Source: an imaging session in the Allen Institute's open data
# The visual cortex of a resting mouse keeps reporting a picture that has stopped moving

This experiment was built for a running mouse. A wheel drove a pattern of stripes across a screen, and now and then the stripes misbehaved, to test whether visual cortex notices when sight disagrees with movement. This mouse mostly sat. For 71% of the 26-minute test it was still, and the stripes stood frozen wherever its last step had left them.

Visual neurons adapt, so a frozen picture might be expected to drop out of cortical activity within seconds. Here it stayed through pauses of up to three minutes, broken only by brief interruptions. Six in ten neurons in primary visual cortex signalled where the stripes lay on the retina, and together they gave that position to within a degree. The signal rose and fell in irregular pulses. It also partly predicted which cells answered when moving stripes suddenly halted, a response often read as a prediction error.

## The circuit and the experiment

Primary visual cortex (V1) receives the retinal image through the thalamus. Its classical "simple" cells have separate zones for light and dark, so they care exactly where a stripe falls. "Complex" cells pool over positions and respond to a stripe of the right orientation anywhere in their field. The lateromedial area (LM) is one of V1's main cortical targets and sends feedback to it.

The mouse was a 103-day-old male in the Allen Institute's OpenScope project. Its neurons, excitatory and inhibitory alike, carried the fast calcium indicator jGCaMP8s, concentrated in the cell body. Over 72 minutes, 1,044 V1 cells and 992 LM cells were imaged about 9.5 times a second, at four depths from roughly 65 to 400 µm. No cell appeared to be counted at two depths. Activity is given as percent change from baseline fluorescence (ΔF/F). The two sites viewed neighbouring parts of the screen, about 20° apart, and stimulus-specific responses appeared within about a tenth of a second of each grating.

The wheel-driven stripes were vertical and repeated every 25° of visual angle. They were interrupted 140 times, for 0.35 s each, by a halt, a blank screen, or a drifting grating rotated by 45° or 90°. Later the same interruptions occurred in a replay of prerecorded motion that the mouse did not control. Brief gratings drifting in 14 directions were shown before and after the wheel-driven period. There was no task or reward.

All measurements below come from this one session. Other work is named as such, and the mechanisms are inferences.

## 1. V1 marks where the stripes lie on the retina

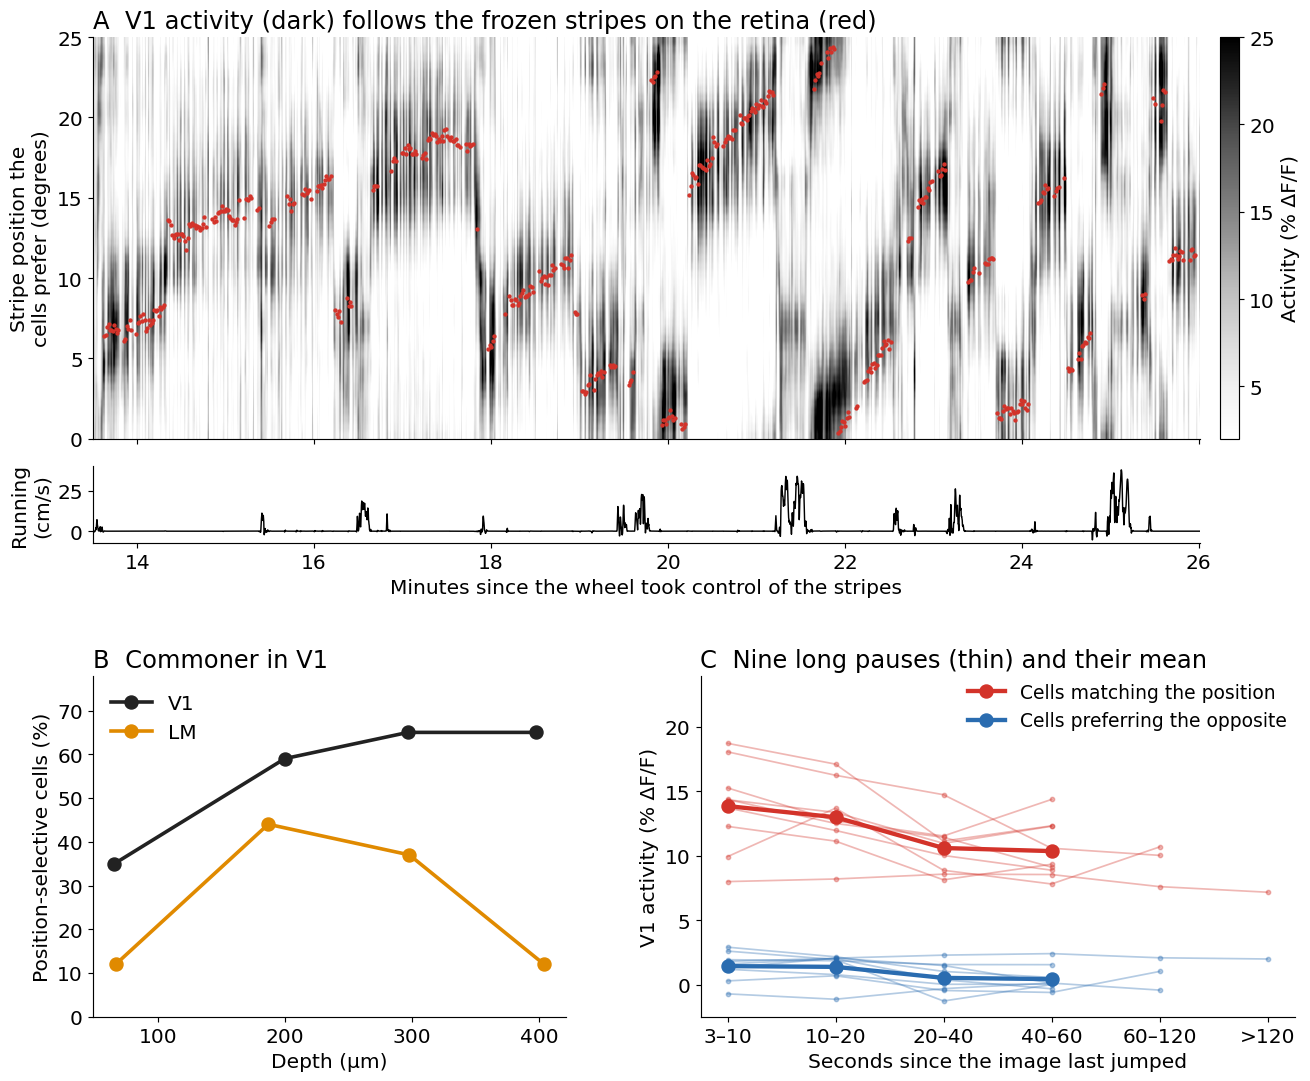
Panel A orders V1 cells by the stripe position they preferred in the first half of the wheel-driven period, and shows their activity in the second half. Whenever the mouse stopped, one band of cells became active and stayed active. When it stopped again with the stripes elsewhere, another band took over. Below, "matching" cells are those that prefer the current position, and "opposite" cells prefer the position with light and dark exchanged.

Position selectivity was present in 60% of V1 cells and 27% of LM cells (panel B). In V1 it rose from 35% at the shallowest depth to 65% at 300 and 400 µm. In LM it peaked at 44% near 190 µm. Single cells were noisy: position explained about a tenth of a typical selective cell's second-to-second variance. The population was precise. One second of V1 activity gave the position with a median error of 0.8°, in pauses not used to learn the code. LM gave 1.2°, and guessing would give about 6°.

The cells followed the retina. Their activity predicted the position on the screen only to about 4°. The precision appeared once the direction of gaze was added, with the eye camera's scale fitted to the neural data. On 12 occasions the eye made a saccade, a quick jump of gaze, while the stripes stayed put. Each time the active band jumped the corresponding way, typically by an amount within 2° of that expected.

Preferences covered the whole cycle evenly. Cells within 50 µm of each other differed by a median of 6°, as much as random pairs. Removing the glow of the surrounding tissue left the precision intact. Neither stray screen light nor a shared background signal would produce such a pattern.

The likely source is the layout of light and dark zones that simple cells inherit from the thalamus. The lower fraction in LM fits pooling over position, although signal quality also differed between imaging planes. One result stretches the textbook account. Among V1 cells that preferred near-vertical drifting gratings, 74% were position-selective, but so were 56% of those preferring near-horizontal ones. Some cells may simply report whether their patch of the world is light or dark.

## 2. The signal weakens by a quarter, then largely holds

In nine pauses the image went more than 40 s without a jump (panel C above). Matching V1 cells averaged 14% ΔF/F at 3–10 s, 11% at 20–40 s and 10% at 40–60 s. They held 9% in the three pauses that ran well beyond a minute. Opposite cells averaged between 0 and 2% throughout. In the longest pause, nearly three minutes without a step or a saccade, matching cells slipped only from 8% to 7%, and V1 still gave the position to 1.2° after the second minute.

Blanks and rotations broke that pause 16 times, and no image stood undisturbed for more than about 50 s. Within that limit the signal needed no refreshing: the error was 0.6° when neither a jump nor a blank or rotation had occurred for 20 s.

The image was never perfectly fixed. The eye drifted, and the stripes crept slightly, for a combined speed of about 0.07° per second. The active band slid along at a similar speed, which gives the sloping tracks in panel A. Across 14 long fixations, faster drift went with faster sliding (correlation 0.69). Cortex was therefore following a motion that would take about six minutes to cover one stripe cycle.

Sustained input from the retina is the simplest explanation, perhaps helped by eye movements too fine for the camera. The early decline could be adaptation or falling arousal, since the pupil also narrowed as pauses lengthened. There is some separate evidence for adaptation. When the stripes briefly rotated by 90°, the previously idle opposite cells outdid the matching cells on 25 of 29 trials, and more so after longer fixation (rank correlation 0.56). That resembles a negative afterimage. The reversal was much weaker for 45° rotations, however, and a blank screen produced it on only 12 of 26 trials, so a true afterimage is not established.

## 3. The response to a steady image comes in irregular pulses

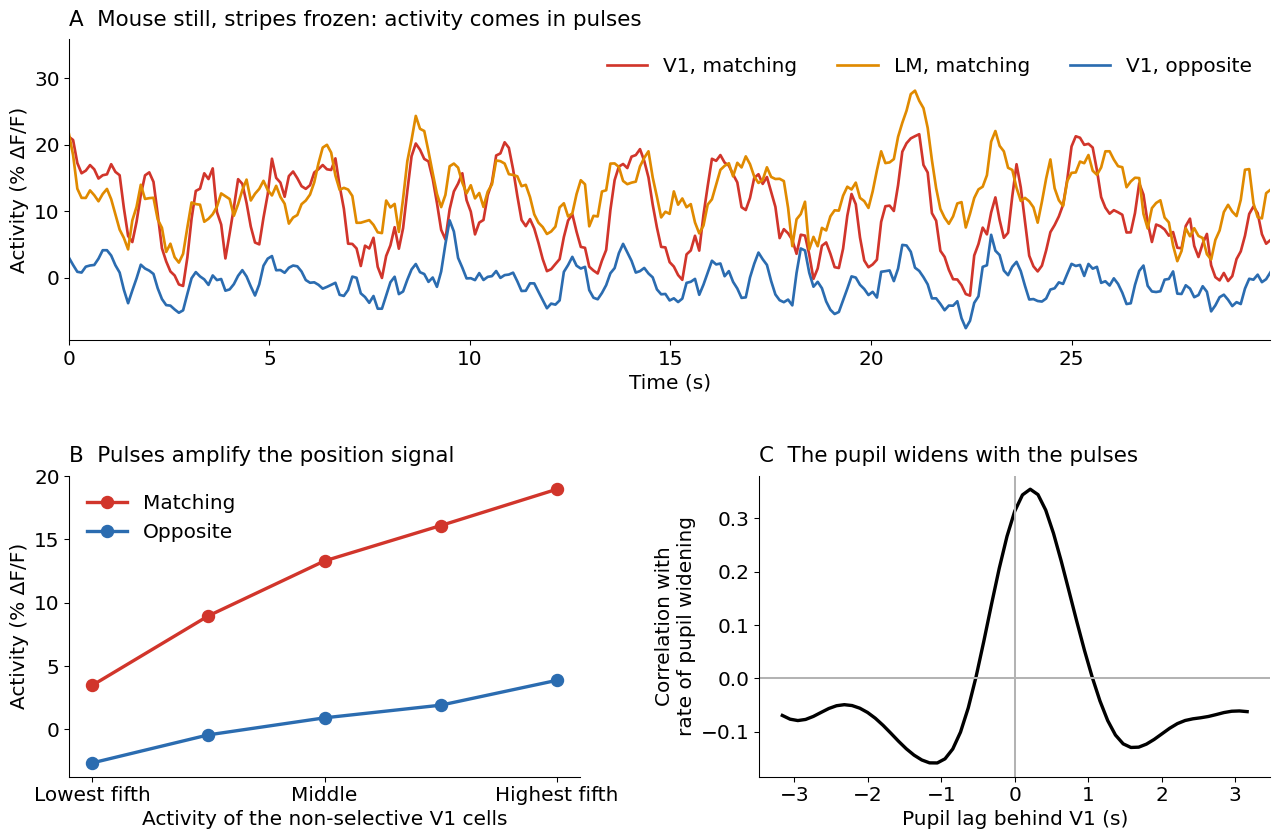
Although the screen was constant, the matching cells rose and fell together (panel A). The swings came in all sizes and kept no fixed beat. Prominent pulses lasted a median of 0.75 s and came a median of 2.1 s apart, or 1.4 s apart if pulses half as tall are counted. Two separate halves of the matching V1 population followed nearly the same time course (correlation 0.89). Matching cells in LM shared much of it (0.56).

The pulses swept through V1 as a whole, including cells with no detectable position preference, but they did not lift all cells equally (panel B). From the quietest to the busiest fifth of moments, matching cells climbed from 3.5% to 19% ΔF/F. Opposite cells went from −3% to 4%. The gap between them, which is the position signal, grew about 2.4-fold. Shared variability thus acted partly as a gain on the picture.

Pulses were barely related to measured eye speed (correlation 0.05) or small wheel movements (0.10). They were more closely tied to the pupil, which widened fastest about 0.2 s after V1 peaked (panel C). That correlation was 0.35, against at most 0.09 for mismatched times.

Other work links rapid pupil dilations to activity in noradrenaline-releasing axons in cortex (Reimer and colleagues, 2016). A plausible guess is that small swings in arousal repeatedly raise and lower the gain of thalamus and cortex, while the retina determines which cells benefit. Whisking and other facial movements were not measured and could accompany the same swings.

## 4. The response to a halt reports where the stripes stopped

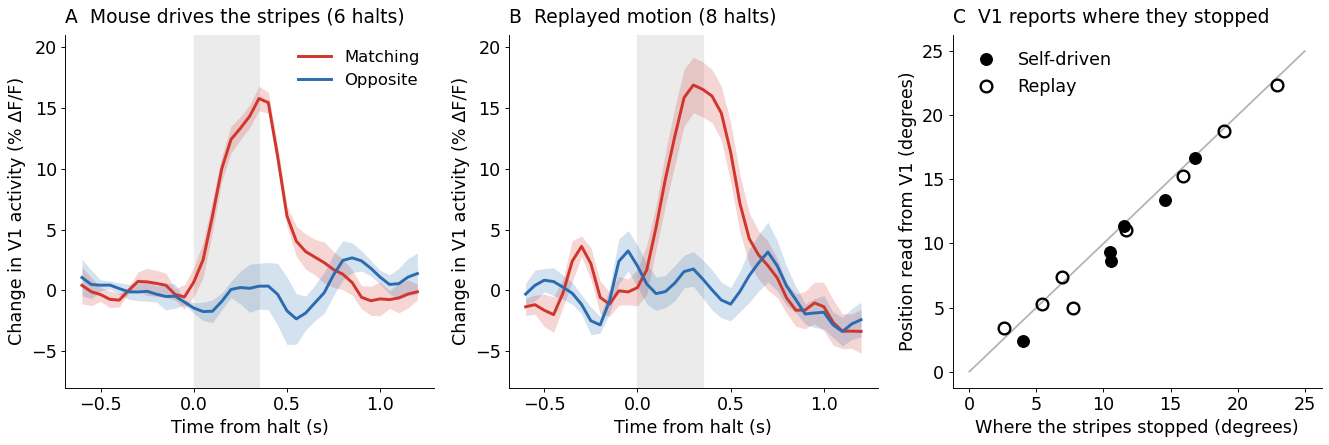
V1 neurons are known to fire when visual flow stops during running, and this has been interpreted as a mismatch between predicted and actual motion (Keller and colleagues, 2012). Muzzu and Saleem (2021) found similar responses without any coupling to running and attributed them to a preference for slow motion. The matter remains disputed. Here the frozen periods supply an independent prediction of which cells should respond to each individual halt.

Only six of the 35 wheel-driven halts fell during sustained running. They raised mean V1 activity by 6.4 percentage points. The eight halts in replay raised it by 6.9 points, as did the five of those in which the mouse was still and had no movement from which to predict flow. LM responded less, by 1.3 points in wheel-driven halts and 2.7 in replay. Halts of stripes that were already frozen did nothing.

The responders changed from halt to halt. In wheel-driven halts, cells matching the stopping position rose by 14 points and opposite cells by 0.2 (panel A; grey marks the halt, and bands show standard errors). In replay the figures were 16 and 0.7 (panel B). Matching cells exceeded opposite cells in all 14 halts. The code learned from the resting mouse recovered the stopping position with a median error of about 1° (panel C).

Part of the halt response therefore looks like the first third of a second of the frozen-image signal. A moving stripe passes quickly through a cell's preferred position, whereas a stopped stripe can stay there. No motor prediction is needed to explain that part.

Position was not the whole story. It predicted a halt's cell-by-cell pattern with a correlation of 0.24, and the average of the other halts did at least as well (0.32), so some cells were generally more responsive to halts. V1 cells without detectable position selectivity also rose, by 6–7 points, although they did so in replay too. A prediction error is not excluded. Six trials cannot reveal a modest extra response or a small specialised group, and this mouse spent only about four minutes of the session running with the stripes under its control.

## 5. A brief rotation quiets both areas for over a second

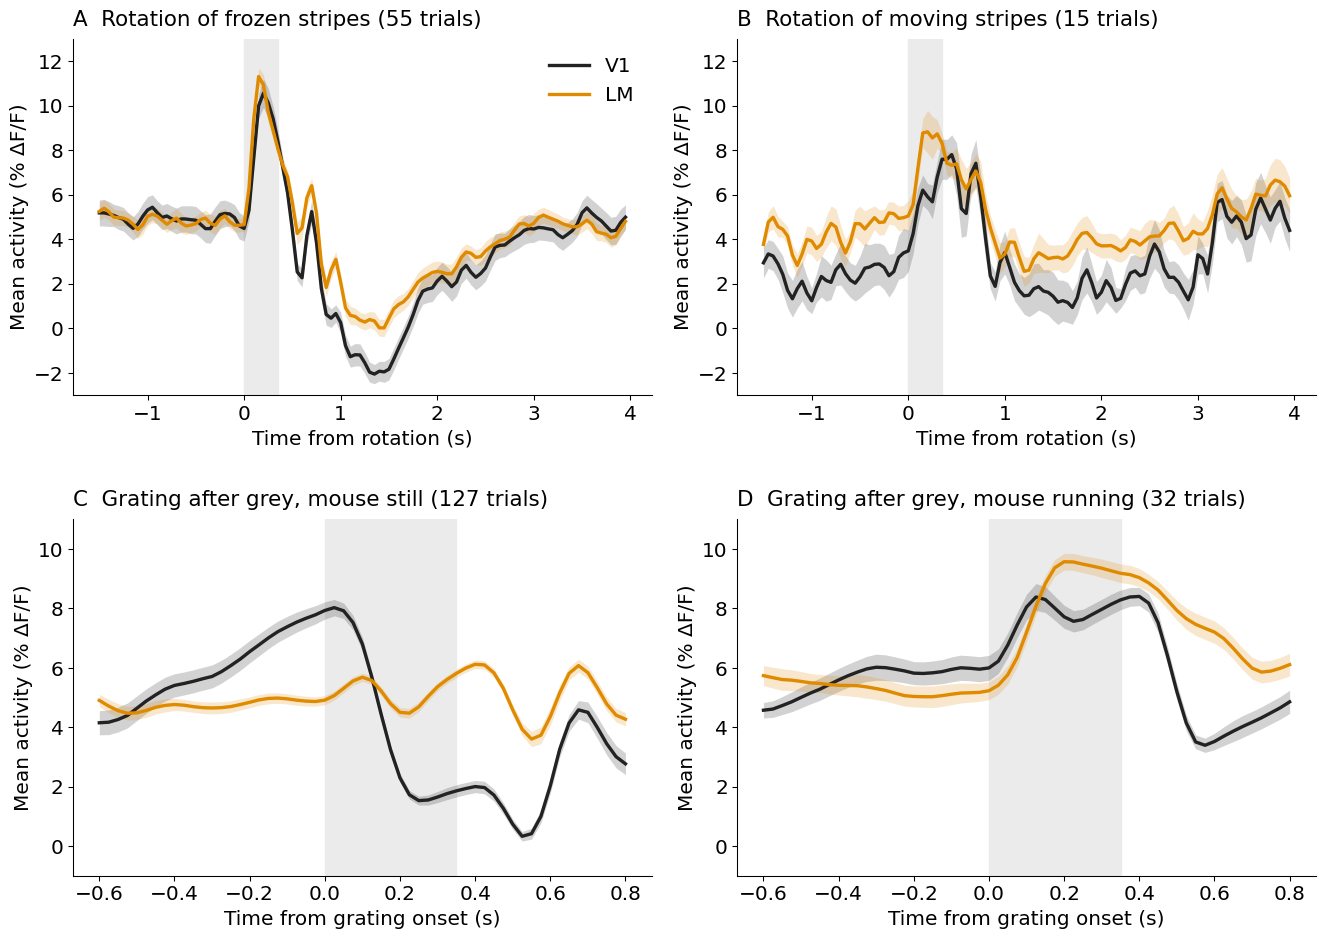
When frozen stripes gave way to a rotated, drifting grating, both areas produced a burst that peaked at about 0.2 s (panel A; grey marks the stimulus). The larger event came after the original stripes had returned. Mean activity fell from 4.9% ΔF/F to about zero, reached its lowest point near 1.4 s, and recovered by about 3 s. The fall occurred on 52 of 55 trials in the still mouse.

Between 0.9 and 1.7 s, 69% of all cells were reliably suppressed and 2% were elevated. At the two deeper V1 levels, at least 90% were suppressed. Firing inferred from the calcium signal dropped to 47% of its previous level, and the activity lost in the lull was about twice that added by the burst. The position signal shrank to a fifth of its size, then returned in the same place.

Fatigue of the cells that had just fired cannot be the whole cause, because cells that the rotation did not excite lost 45% of their activity too. The lull was also present before any correction for background fluorescence, and it did not weaken over the session. It depended on the stimulus and its context. A blank of the same length was followed by only a short dip. Rotations of the moving stripes in the later replay left inferred firing at 84% of its previous level (panel B), though V1 then had less activity to lose.

The lull appears to be a network event that interrupts the pulsing state. Slow inhibition recruited by the burst, in cortex or thalamus, is a reasonable guess. Whatever the cause, a third of a second of a different grating weakened the representation of the standing scene for about two seconds.

## 6. At rest, V1 is busier on grey than under a drifting grating

The session contained no long blank period, but one block separated vertical drifting gratings by grey gaps of varying length. In the still mouse, V1 activity climbed through these gaps, from 1.7% ΔF/F after the shortest to 9.6% after 1.5 s. The next grating cut it down (panel C above). After gaps of at least three quarters of a second, the mean fell from 7.1% to 1.8%. The grating suppressed 69% of V1 cells and excited 8%, and at 300 µm it suppressed 85%. LM was nearly balanced, with 33% suppressed and 26% excited. Grey needed time to act: in a block where gratings ran back to back, a quarter-second blank lowered V1 activity.

Running reversed the grating's effect (panel D). It then raised V1 from 5.9% to 7.9%, and LM from 5.1% to 9.2%. Those trials came from only three running bouts, but the two blocks with 14 directions separated by grey agreed. Every direction left mean V1 activity below its blank-screen level at rest, and above it during running.

Large stimuli are known to suppress most mouse V1 neurons through their surrounds, and locomotion weakens this suppression (Ayaz and colleagues, 2013). That probably contributes here, but motion mattered as well as size. In the still mouse, a full-screen vertical grating left V1 at 6.8% when flashed without motion and at 1.4% when it drifted. Release from this suppression could also add to the halt response. Running and arousal cannot be separated in these data, and the activity on grey may include a rebound from the preceding grating.

Grey-screen activity shared the broad organisation of the pulses. V1 cells that followed the population most closely on grey also did so in front of frozen stripes (correlation 0.58 across cells). It carried only a trace of the position groups. Within a single fixation on frozen stripes, pairs of cells with similar preferences correlated at 0.06 and opposite pairs at 0.04. In the 74 s of grey available, the values were about 0.03 and 0.02. The common fluctuation thus needed no image, and it was mainly changes of stripe position that divided the cells sharply into groups.

## 7. Preferences mostly hold

Position preferences were steady. Between the two halves of the wheel-driven period, selective V1 cells shifted by a median of 1.1° within the 25° cycle.

About two thirds of cells in each area distinguished among the drifting directions (69% in V1 and 68% in LM). Half an hour later, their preferred orientation had turned by a median of 12° in V1 and 7° in LM. Much of that is measurement noise, but not all. With the mouse still, two independent estimates of a V1 cell's tuning correlated at 0.45 within a block and 0.35 across blocks. In LM the values were 0.60 and 0.53. LM's smaller turn mostly reflects its more reliable responses: among equally reliable cells, the turn was 10° in V1 and 9° in LM.

Behavioural changes can masquerade as drift in neural tuning (Sadeh and Clopath, 2022), and V1's sensitivity to stripe position makes gaze an obvious suspect. Gaze explained little of the change. Even with horizontal gaze matched to within 2°, single-trial V1 patterns were less alike across blocks than within them (correlations of 0.08 and 0.11). Adaptation, arousal and a 4–8 µm drift in focus all remain possible, so the change should not be taken as learning.

## What this session suggests

In this resting mouse, two things shaped V1 activity in front of a still scene. The retinal image selected which cells were active, precisely and for as long as the pauses lasted. The state of the network appeared to set how strongly they fired, raising them in pulses and lowering them after an abrupt change. LM carried a sparser version of the position signal and answered drifting gratings more reliably.

A stationary mouse facing stationary stripes is therefore far from a neutral baseline, and a halt is itself a stimulus with specific content. Whether the same holds in a mouse with long experience of controlling its visual world is a question for other sessions.

